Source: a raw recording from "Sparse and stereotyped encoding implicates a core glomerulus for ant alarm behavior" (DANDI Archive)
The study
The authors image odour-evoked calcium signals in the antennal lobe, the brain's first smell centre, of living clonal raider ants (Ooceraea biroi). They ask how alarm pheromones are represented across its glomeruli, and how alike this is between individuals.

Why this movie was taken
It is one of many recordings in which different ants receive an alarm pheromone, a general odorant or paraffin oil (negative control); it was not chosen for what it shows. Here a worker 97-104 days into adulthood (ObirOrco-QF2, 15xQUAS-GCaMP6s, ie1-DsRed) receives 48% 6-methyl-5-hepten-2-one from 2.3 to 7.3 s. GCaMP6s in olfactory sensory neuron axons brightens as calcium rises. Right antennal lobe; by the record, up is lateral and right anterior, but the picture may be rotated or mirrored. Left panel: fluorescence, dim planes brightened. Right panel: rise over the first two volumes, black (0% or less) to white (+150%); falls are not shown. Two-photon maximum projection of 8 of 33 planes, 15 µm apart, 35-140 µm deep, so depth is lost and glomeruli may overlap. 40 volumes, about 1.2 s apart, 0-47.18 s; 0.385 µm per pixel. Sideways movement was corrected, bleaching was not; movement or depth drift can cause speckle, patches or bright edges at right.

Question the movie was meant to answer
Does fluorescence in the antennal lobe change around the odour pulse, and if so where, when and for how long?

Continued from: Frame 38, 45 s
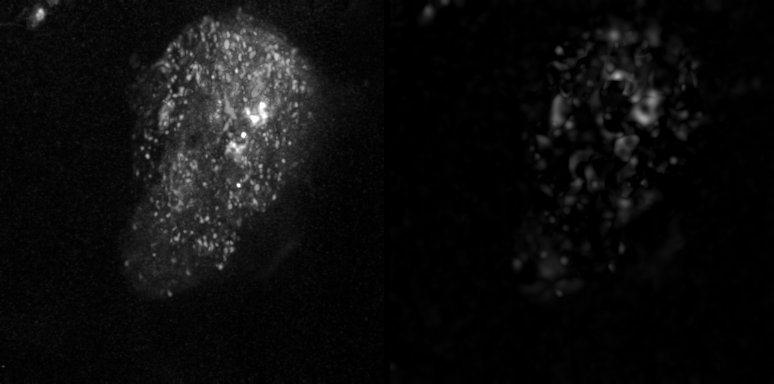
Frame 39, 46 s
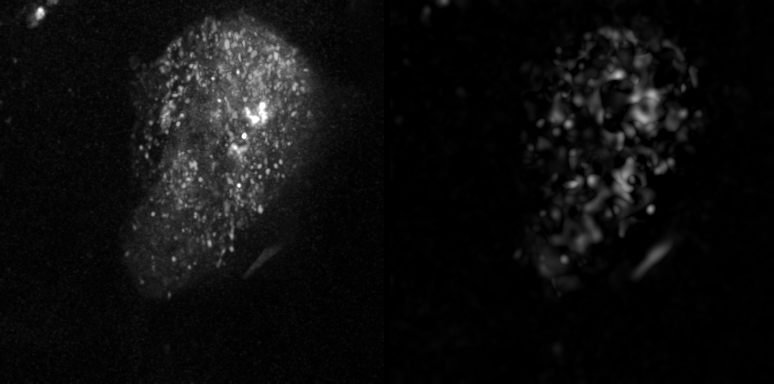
The brain most likely continues the depth shift that began at 45 s, and the lobe-wide rise grows with it, so this is not convincing broad odour input. Within about a second the mosaic thickens most in the narrow half, as angular, branching patches rather than rounded glomeruli. The strand outside the lobe also returns strongly, and the resemblance to 31 s is now closer, although the second bright cluster has shrunk slightly.

The first territory keeps its strong ring at about 50%. It had sunk to little more than 10% in the quieter volumes at 41-44 s, so most of this return probably comes from displaced tissue rather than renewed firing in its sensory axons. The elongated patch at the lobe margin breaks down into a smaller wedge, so a sustained local response there is unlikely.

Almost 39 s after valve closure, this one territory remains the only glomerulus-like candidate for an odour response in these planes. A weaker response, or one between the sampled planes, could have been missed.

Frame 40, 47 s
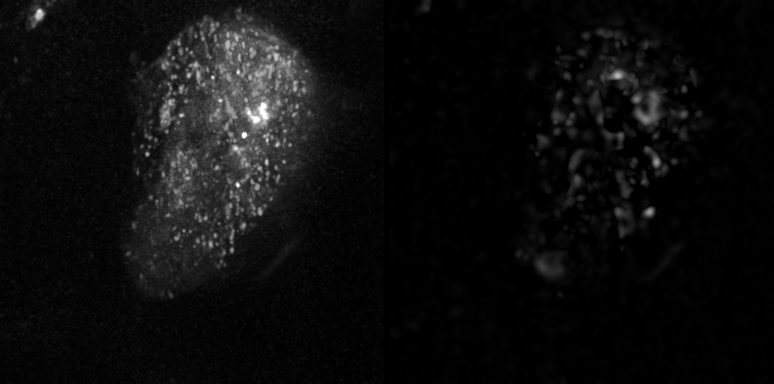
The brain most likely swings back in depth within about a second, as it did between 31 and 33 s. The second bright cluster nearly vanishes, the mosaic thins most in the narrow half, and the strand outside the lobe fades. The first territory dims in the same step but keeps its ring, near 40% above baseline, so depth explains the step while some calcium may still linger in its sensory axons.

The territory near the narrow tip stands out as a smooth, rounded patch once the mosaic clears. It recurs in place, as a glomerulus with spontaneous input might, but its tissue is dim at rest and no brighter than at the start, so a recurring depth is likelier.

The recording ends almost 40 s after valve closure with one probable glomerular response: a territory that emerged around 8-11 s, grew to 19 s and then declined unevenly. This argues against strong, broad recruitment in these planes and for sparse input, as seen with other alarm pheromones in this species [PMC11265976]. Movement or sparse sampling could hide weaker responders.

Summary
In this ant's antennal lobe, olfactory sensory neurons expressing Orco carry odour signals from the antenna into glomeruli. GCaMP6s reports calcium in their axons, the lobe's input. During the pulse (2.3 to 7.3 s), the axons showed only flecks and patches that came and went. One territory in the wide half, about 10 µm across, was a haze at 8-10 s and a compact patch at 11 s, then grew to about 100% at 19 s. It declined unevenly to little more than 10% at 41-44 s, with flares at 30-31 and 45-46 s. The brain probably moved repeatedly through depth: puncta rearranged, a strand outside the lobe came and went, and a second bright cluster grew in view at 13-21, 30-31 and 45-46 s. Movement explains most of the swings, but not the whole rise: when the rest of the lobe was quiet, the territory still stood about 20-30% above baseline at 17, 28 and 35 s, against a few per cent during the pulse. Calcium in one glomerulus is the likeliest cause. A second rounded territory near the narrow tip came and went from 24 s and is probably movement.

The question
Yes, probably. Fluorescence rises in one territory of the wide half, faintly from 8 s and clearly from 11 s, almost 4 s after valve closure; related recordings in this species place the response peak in about this window [PMC11265976]. It is strongest at 19 s and lasts at least to 35 s; after 41 s it is weak except when the tissue shifts (compare 7, 11, 19, 35 and 41 s). In another recording of this ant with the same ketone, the same place rises and stays bright. Cause is not proven, because no paraffin oil trial of this ant was compared and movement changes the rise's size and apparent duration. Strong, broad recruitment in these planes is unlikely; a weak response, or one between planes, could be missed.

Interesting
1. The wide-half territory outlasts the odour by about 30 s or more, often as a ring. This could be long-lasting calcium in axons at a glomerular rim, with depth shifts exaggerating it. Confidence in calcium: fairly high; in the odour as cause: moderate. Repeat odour and paraffin oil trials in the same ant, with dense z-sampling and a calcium-insensitive marker in the same axons.

2. The narrow-tip territory recurs from 24 s, close to a ring-like territory visible at rest at 0 s, but its fluorescence never exceeds its starting level. It could be a spontaneously active glomerulus, or more likely one revisited in depth. Confidence in activity: low. Record long odour-free baselines, then silence the antennal nerve.

3. Similar structures return: the forked cluster at 6, 8, 12, 19, 33, 40 and 42 s, the second cluster at 13-21, 30-31 and 45-46 s. The brain probably rocks through recurring depths, perhaps driven by muscle or haemolymph pumping. Confidence: fairly high for movement, low for its cause. Image faster while filming muscles and heart, then immobilise the muscles.

